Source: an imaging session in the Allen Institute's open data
# A resting mouse twitches, and a few inputs to its visual cortex report it

For about four minutes of this recording the mouse went nowhere. It sat on its running wheel while stripes drifted across a screen. Every four seconds or so it made a tiny movement that rocked the wheel by about one degree. By the usual standard of running or not running, it was still.

Some of the inputs to its visual cortex registered most of those twitches. At one spot on a dendrite, glutamate rose after 51 of 54 of them, on average by more than most visual inputs rose for their favourite stripes. That spot did not respond to the stripes. Elsewhere on the same sets of branches, other inputs signalled the orientation of the stripes, their rhythm or their disappearance. The session gives a small sample of the mixture that cortical dendrites receive, before the cells turn it into spikes.

## The dendrites and the experiment

A cortical neuron collects thousands of excitatory synapses, from nearby cells, other cortical areas and the thalamus. Each releases glutamate. The sensor iGluSnFR4f sits on the cell surface and brightens briefly when glutamate arrives. It is known to detect single vesicles in the living brain (Nature Methods, 2025; PMC12904790). On a dendrite it reports what the cell is being told, and says nothing directly about whether the cell fires.

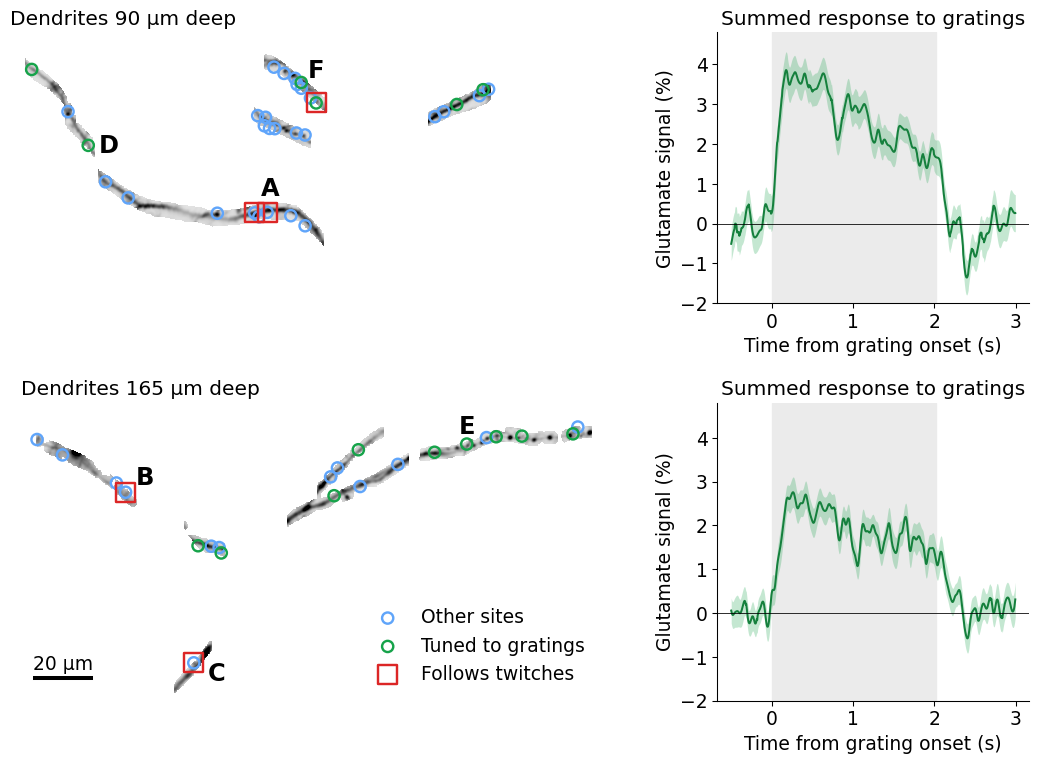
The mouse was a wild-type male, about four and a half months old, awake, head-fixed and with no task. Stretches of dendrite were imaged in visual cortex at two depths at once, 90 and 165 µm, roughly a hundred to two hundred times a second. These depths correspond to about the border of layer 1 and the upper part of layer 2/3. The records do not give the cell type or the exact visual area, or say how many neurons the branches belong to.

The branches carried 54 candidate release sites, 32 shallow and 22 deep. A site is a patch up to about 4 µm long and may hold more than one synapse. Six are lettered in the figure because they recur below. The "summed" signal is everything imaged at one depth, including the membrane and background between sites. All response sizes are percentage changes in the sensor's brightness, and bands around curves are standard errors.

After 30 seconds of grey screen, the mouse saw striped gratings for two seconds each, with one second of grey between them. They drifted at two cycles per second in 14 of 16 evenly spaced directions, each shown seven times. Seven stationary gratings and seven blanks were mixed in. Imaging continued for four minutes after the stimuli ended, with the screen apparently darker. Stimulus times come from a light sensor on the screen, and movements of the brain lined up with those of the wheel to within about 50 ms.

The findings below come from ten minutes in this one animal. Earlier work and guesses are marked as such.

## 1. Five sites follow the twitches, each with its own timing

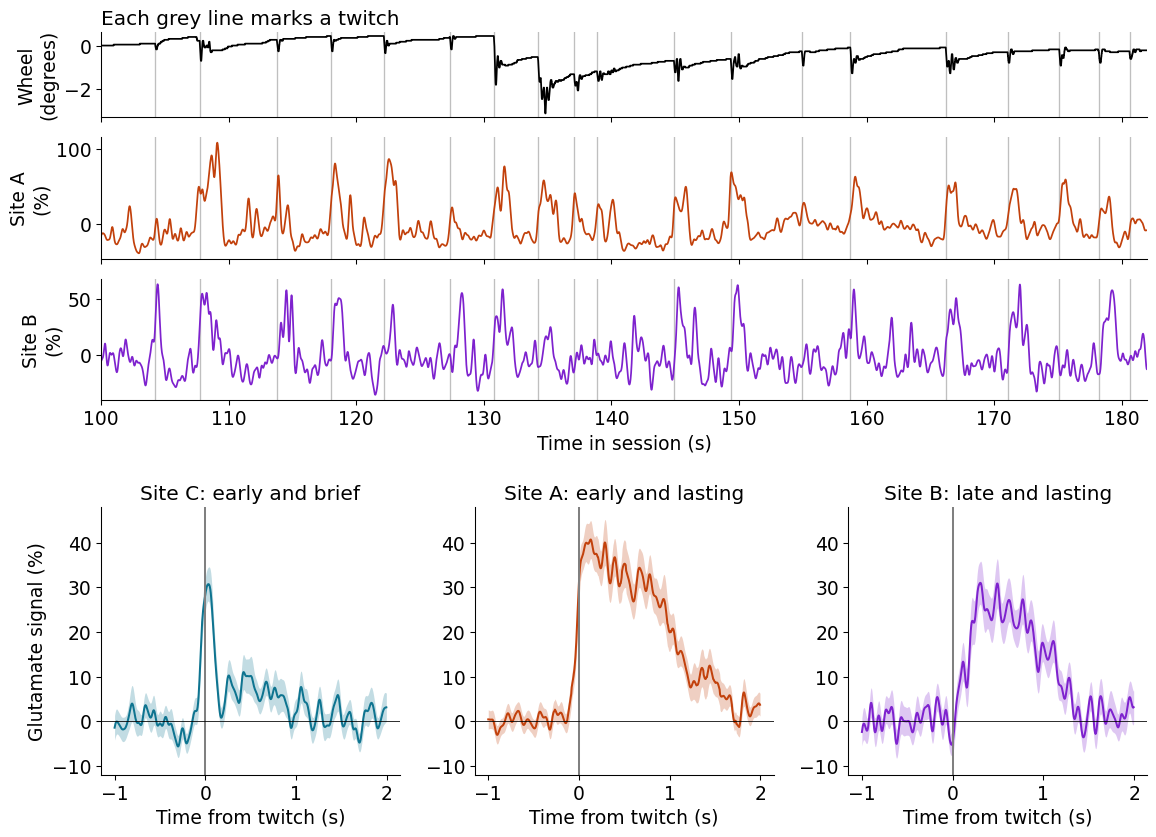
The twitches were stereotyped. They came a median of 4.2 seconds apart, lasted about 0.4 seconds and turned the wheel by 0.9 degrees. Nearly all began with a backward push. They had no fixed relation to the gratings.

Five of the 54 sites followed them far more closely than chance allows. Site A, on a shallow branch, rose by 33% averaged over the next second (the traces show its strongest stretch). It was halfway up 25 ms before the wheel moved and stayed high for about a second, well after the movement ended. Site B, on a deep branch, rose by 21% but reached half height about 190 ms after the wheel moved. Site C, also deep, gave a brief burst that peaked at 30%, lasting from about 50 ms before the movement to 110 ms after it. Two more shallow sites rose by 15% and 9%. The weaker of those lay only 4 µm from A and may share its source.

The responses of A, B and C were at least as large on the grey screen as during gratings, so they did not depend on stripes sliding across the retina. B and C did not grow reliably with the size of the twitch. A did: after the first minute, it rose by 25% for the smallest third of twitches and 44% for the largest.

The obvious rival is that a twitch shifts the brain and pushes something bright into view. The tissue did move, by about a third of a micrometre, and its sideways shift lasted about a second, much like the responses of A and B. But shifts between twitches predicted almost none of the responses. About four-fifths of each site's response remained when measured tissue movement was allowed to compete as an explanation. Nearly half remained even when movement was credited with everything it could explain. About a dozen further sites showed rises or falls, mostly small, that cannot be confidently separated from movement.

Spontaneous movements are known to be accompanied by widespread activity in mouse visual cortex, far more than in monkeys (Talluri and colleagues, 2023; PMC10620084). Here the strong part of that signal was concentrated at about one site in ten. One known route is the pulvinar, a thalamic nucleus that sends visual cortex a non-visual signal around rapid eye movements (Miura and Scanziani, 2022; PMC9534749). A reasonable guess is that C carries a brief signal of this kind, while A and B carry a slower surge of arousal or feedback from the body. No eye video was available. The small lead of A and C over the wheel does not prove a motor command, because the brain itself began to move about as early.

## 2. Two twitch inputs also report walking, while a third falls quiet

The mouse also made about ten larger movements, most of them short walks in the last 80 seconds of the gratings. Site B rose by about 33% when these began, then fell back to baseline within two seconds while the mouse kept going. Site C stayed about 22% above baseline. B therefore marks the start of a movement, and C also follows its continuation.

Site A was active for only about four minutes. It barely answered the first six twitches (3%), which came soon after an early walk. It then switched on, and burst briefly at the start of all three bouts of stronger fidgeting in that period. Once the late walks began it was almost silent, whether the mouse moved or not.

After the stimuli ended, the wheel was no longer recorded, but 16 likely twitches could be recognised from the brain's movement alone. B and C responded to these as before, by 31% and 27%. None of the three shallow sites did so clearly, and A showed nothing. Both of A's long quiet spells followed walking, so it may operate only in settled rest, although it could instead have drifted into and out of focus.

Walking is known to strengthen the visual responses of many neurons in mouse visual cortex. No such gain was detectable in the summed input here. Grating responses were 3.1% during walking against 2.7% otherwise on the shallow branches, and about 1.5% against 2.0% on the deep ones. With only 15 and 11 walking trials, a moderate gain could have been missed. Sixteen individual sites did change their level during walking, but dim sites tended to brighten and brighter ones to dim, as blurring would cause. C is a likely exception, since red light from the same spot, which blurring would also alter, barely changed.

## 3. Selective inputs add up to a broad visual drive

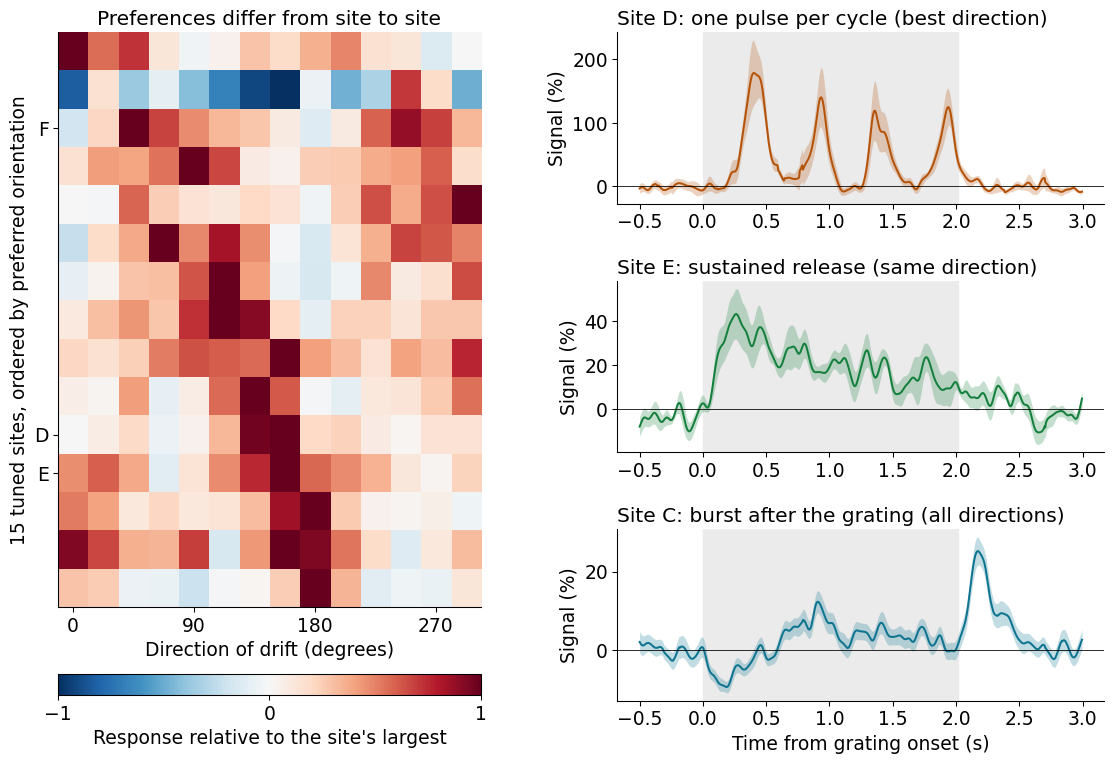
Drifting gratings raised the summed glutamate signal by 2.8% on the shallow branches and 1.9% on the deep ones, or 3% and 5% at the sites alone. Blanks gave no rise. The response reached half height in about 60 ms and sagged by a third to a half over the two seconds. It had the delay of a neural response, with no clear step at onset of the kind that stray screen light would cause.

Twenty-nine of the 54 sites responded during the gratings, and 15 of them distinguished between directions, about half of these unmistakably. On trials not used to pick its preference, the typical tuned site rose by 19% for its best direction, 11% for the opposite direction and only 3% for stripes at right angles. These inputs cared more about the orientation of the stripes than about which way they moved. The tuning remained when the signal common to each depth was taken away, and when walking trials were left out. One site expressed its tuning mainly by falling below baseline for the orientations it disliked.

Preferences differed widely along the branches. The six pairs of tuned sites within 12 µm of each other differed in preferred orientation by 54 degrees on average. More distant pairs differed by 44 degrees, and random preferences would give 45. The sample is too small to exclude clustering, but it agrees with earlier reports that tuned inputs are scattered almost randomly along mouse dendrites (summarised in Nature Communications, 2019; PMC6879601). Because only a few sites respond strongly to any one grating, large local signals average into a sum of a few percent.

Inputs also differed in rhythm. Site D received glutamate in four separate pulses, one for each cycle of the grating. The first reached about 175%, and the signal fell almost to baseline between pulses. Site E preferred the same direction but gave a sustained response with no clear locking to the cycle. Among the 15 tuned sites, five had a clear ripple, ranging from about 0.5 to 1.2 times their mean response. D and E resemble the textbook simple cells, which respond when a stripe is in the right place, and complex cells, which respond wherever it is. Such cells are plausible sources, although the sites did not fall into two sharp classes, and one that pools several rhythmic synapses could also look steady.

## 4. One input bursts when a moving grating vanishes

Site C, the one with the briefest twitch response, had an unusual visual response as well (bottom right of the figure above). When a drifting grating appeared, its signal fell by 6% over the first 0.4 seconds, then recovered. When the grating vanished, it burst to a peak of 26% about 150 ms later. No other site showed a reliable rise at that moment.

Over a 0.3-second window the burst averaged 16%, and it was still 13% on resting trials with no twitch nearby. It depended on what had just been shown, ranging from about zero after some directions to 38% after the best. It did not follow blanks. Nor did it follow the removal of a stationary grating (−2%, over seven trials), although drifting gratings of that orientation produced it.

The dip suggests an axon that releases glutamate continuously and is briefly suppressed by the onset of motion. The burst could be a rebound as inhibition lifts. If the twitch and visual signals come from one axon, its parent cell responds both when a moving scene disappears and when the mouse starts to move. That is a guess, since two adjacent synapses could produce the same combination.

## 5. Inputs wax and wane within minutes

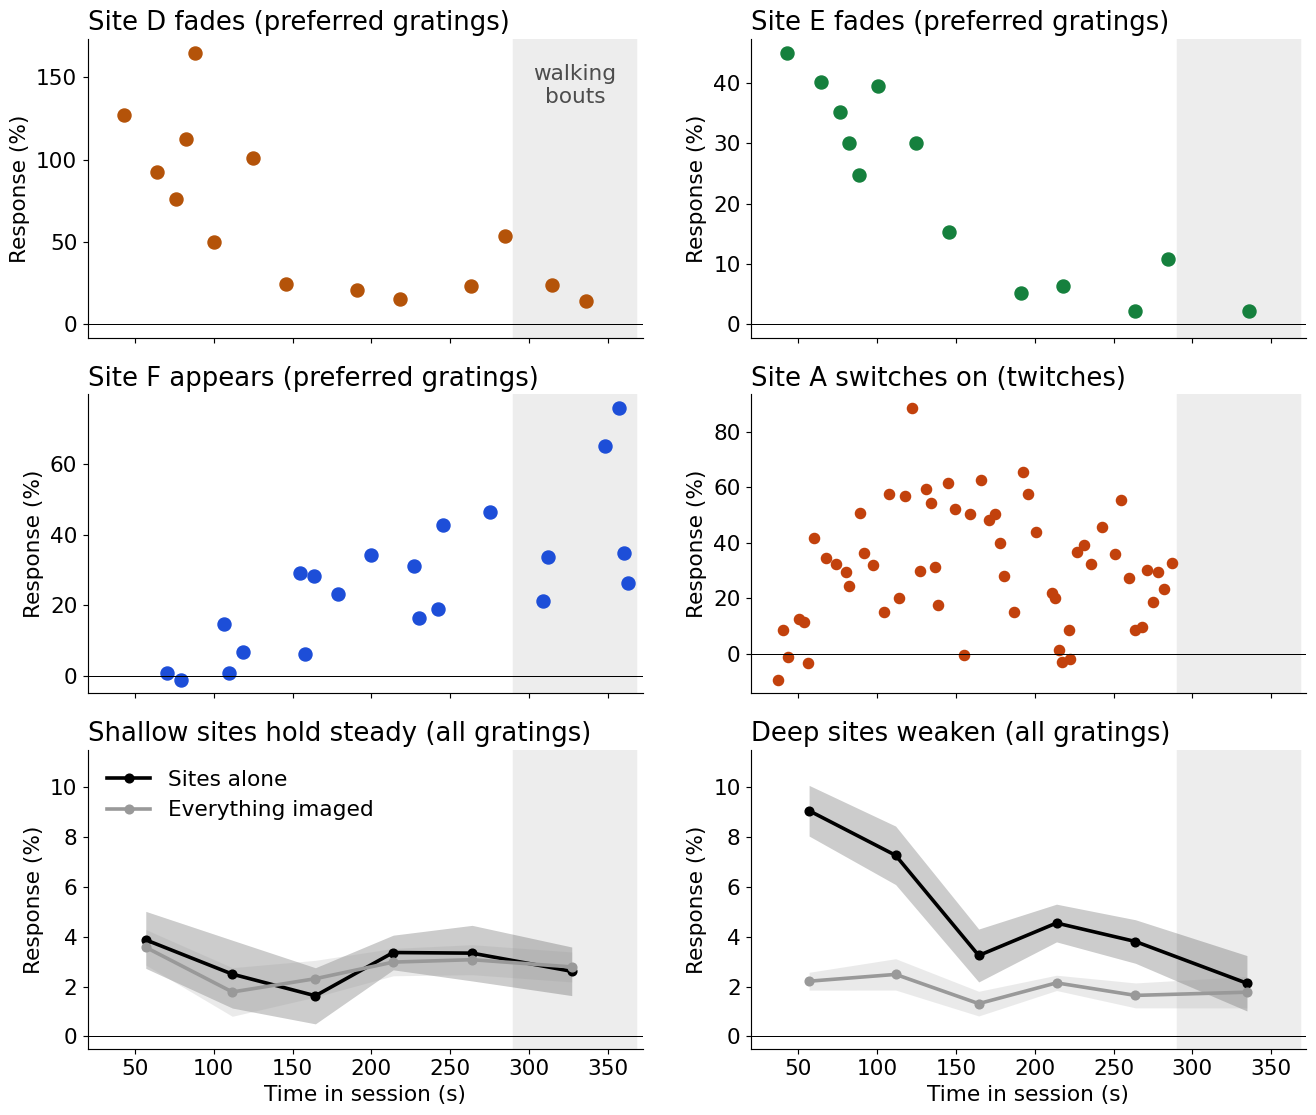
The strongest visual input did not stay strong. In the first 140 seconds of the session, site D responded to its preferred gratings by about 100%. Over the next two and a half minutes it gave 26%. Site E fell from 32% to 9% over the same period. Site F went the other way, from 3% to 28%. All of this happened before the late walking began, as did A's switching on.

These are the clearest cases. Of the 15 tuned sites, three weakened reliably and one strengthened, and the spread of trends across all 15 exceeded that in any of 1,000 shuffles of trial order. Gains did not always balance losses. The shallow sites together held at about 3%, but the deep sites lost half their response, falling from 8.2% to 3.9%, led by E and a neighbour on its branch. The summed signal, which includes much besides the sites, hid most of this. It went from 2.7% to 2.8% on the shallow branches and from 2.4% to 1.7% on the deep ones, with no reliable trend.

Uniform bleaching of the sensor cannot explain these changes. Resting brightness at D, E and F changed by 8% or less, and bleaching would not make a response appear. Other explanations remain open. D and E lie at different depths but prefer the same gratings, and those happened to be shown often early on, so the cells supplying them may have adapted. A slow change in gaze or arousal could also favour some inputs over others. Finally, the tissue drifted by about half a micrometre in depth. The microscope tracked this, but a small residual error could matter for something as small as a synapse.

The changes are therefore not evidence of learning. They do show that a few minutes of averaging can describe a set of inputs that were never all strong at once.

## 6. Nearly half the sites show no sustained response to gratings

Twenty-five sites, 46% of the total, showed no sustained or rhythmic response while the gratings drifted. Twelve of these were mostly dim and fluctuated little beyond the noise expected from counting photons. They may be too faint to reveal a response, or not be active synapses at all, so the fraction probably overstates how many real inputs ignore gratings.

The other thirteen, mostly brighter, had slower fluctuations consistent with real release. Three were twitch sites, including A and also C, whose visual signals mark mainly a grating's start and end. Without the wheel record, A would have looked like a vigorous input firing at random. The remaining ten have no clear driver. They may prefer patterns that were not shown, since the gratings had only one stripe width and one speed, or they may follow whisking, eye movements or other behaviour. The twitch and visual groups also overlap: one of the five twitch sites was clearly tuned for orientation.

## 7. Weakly related inputs produce large shared swings

Once the average response to each grating is set aside, two sites had very little in common. Their correlation over fifth-of-a-second intervals averaged 0.02, a figure that photon noise pushes down. Among sites with a clear signal, those within 10 µm correlated at 0.07 and more distant ones at 0.03. Spread of light or glutamate could account for that local excess.

The summed signals behaved quite differently. Those of the shallow and deep branches, about 75 µm apart, correlated at 0.48 (0.36 for the sites alone). These sums fluctuated by 2 to 3%, as much as the average response to a grating. The correlation was 0.45 after allowing for tissue movement, 0.49 away from twitches, and 0.40 after the stimuli had ended. It had a sharp peak about 140 ms wide, with neither depth leading. That is too quick for changes in blood volume, though these could contribute to its slower part. The two depths shared almost nothing above 20 cycles per second, which argues against leakage between the two recordings.

The likely cause is that the surrounding network rises and falls in activity as a whole, nudging many axons slightly at once. Summing across a dendrite cancels what is private to each synapse and keeps what is common. The most closely coupled pair of individual sites was A and B, at 0.34, although they lie at different depths. Away from twitches their correlation halved, so behaviour accounts for much of what they shared.

## What the branches receive

In this mouse, the dendrites received a scattered set of orientation-tuned inputs, a few strong inputs tied to small movements, and a weak fluctuation common to many sites. In the sum, gratings outweighed twitches. A twitch raised the shallow signal by 2.4% over a third of a second, and the deep signal by only 0.7%, whereas a full-contrast grating held them 2.8% and 1.9% higher for two seconds.

Whether any of this moved the cells' voltage is unknown. A red voltage sensor was also being tested, but its signal could not be separated from spillover of the green glutamate signal and stray light. The results describe input alone, and they show that individual sites on a visual dendrite can closely follow the behaviour of an animal that appears to be sitting still.

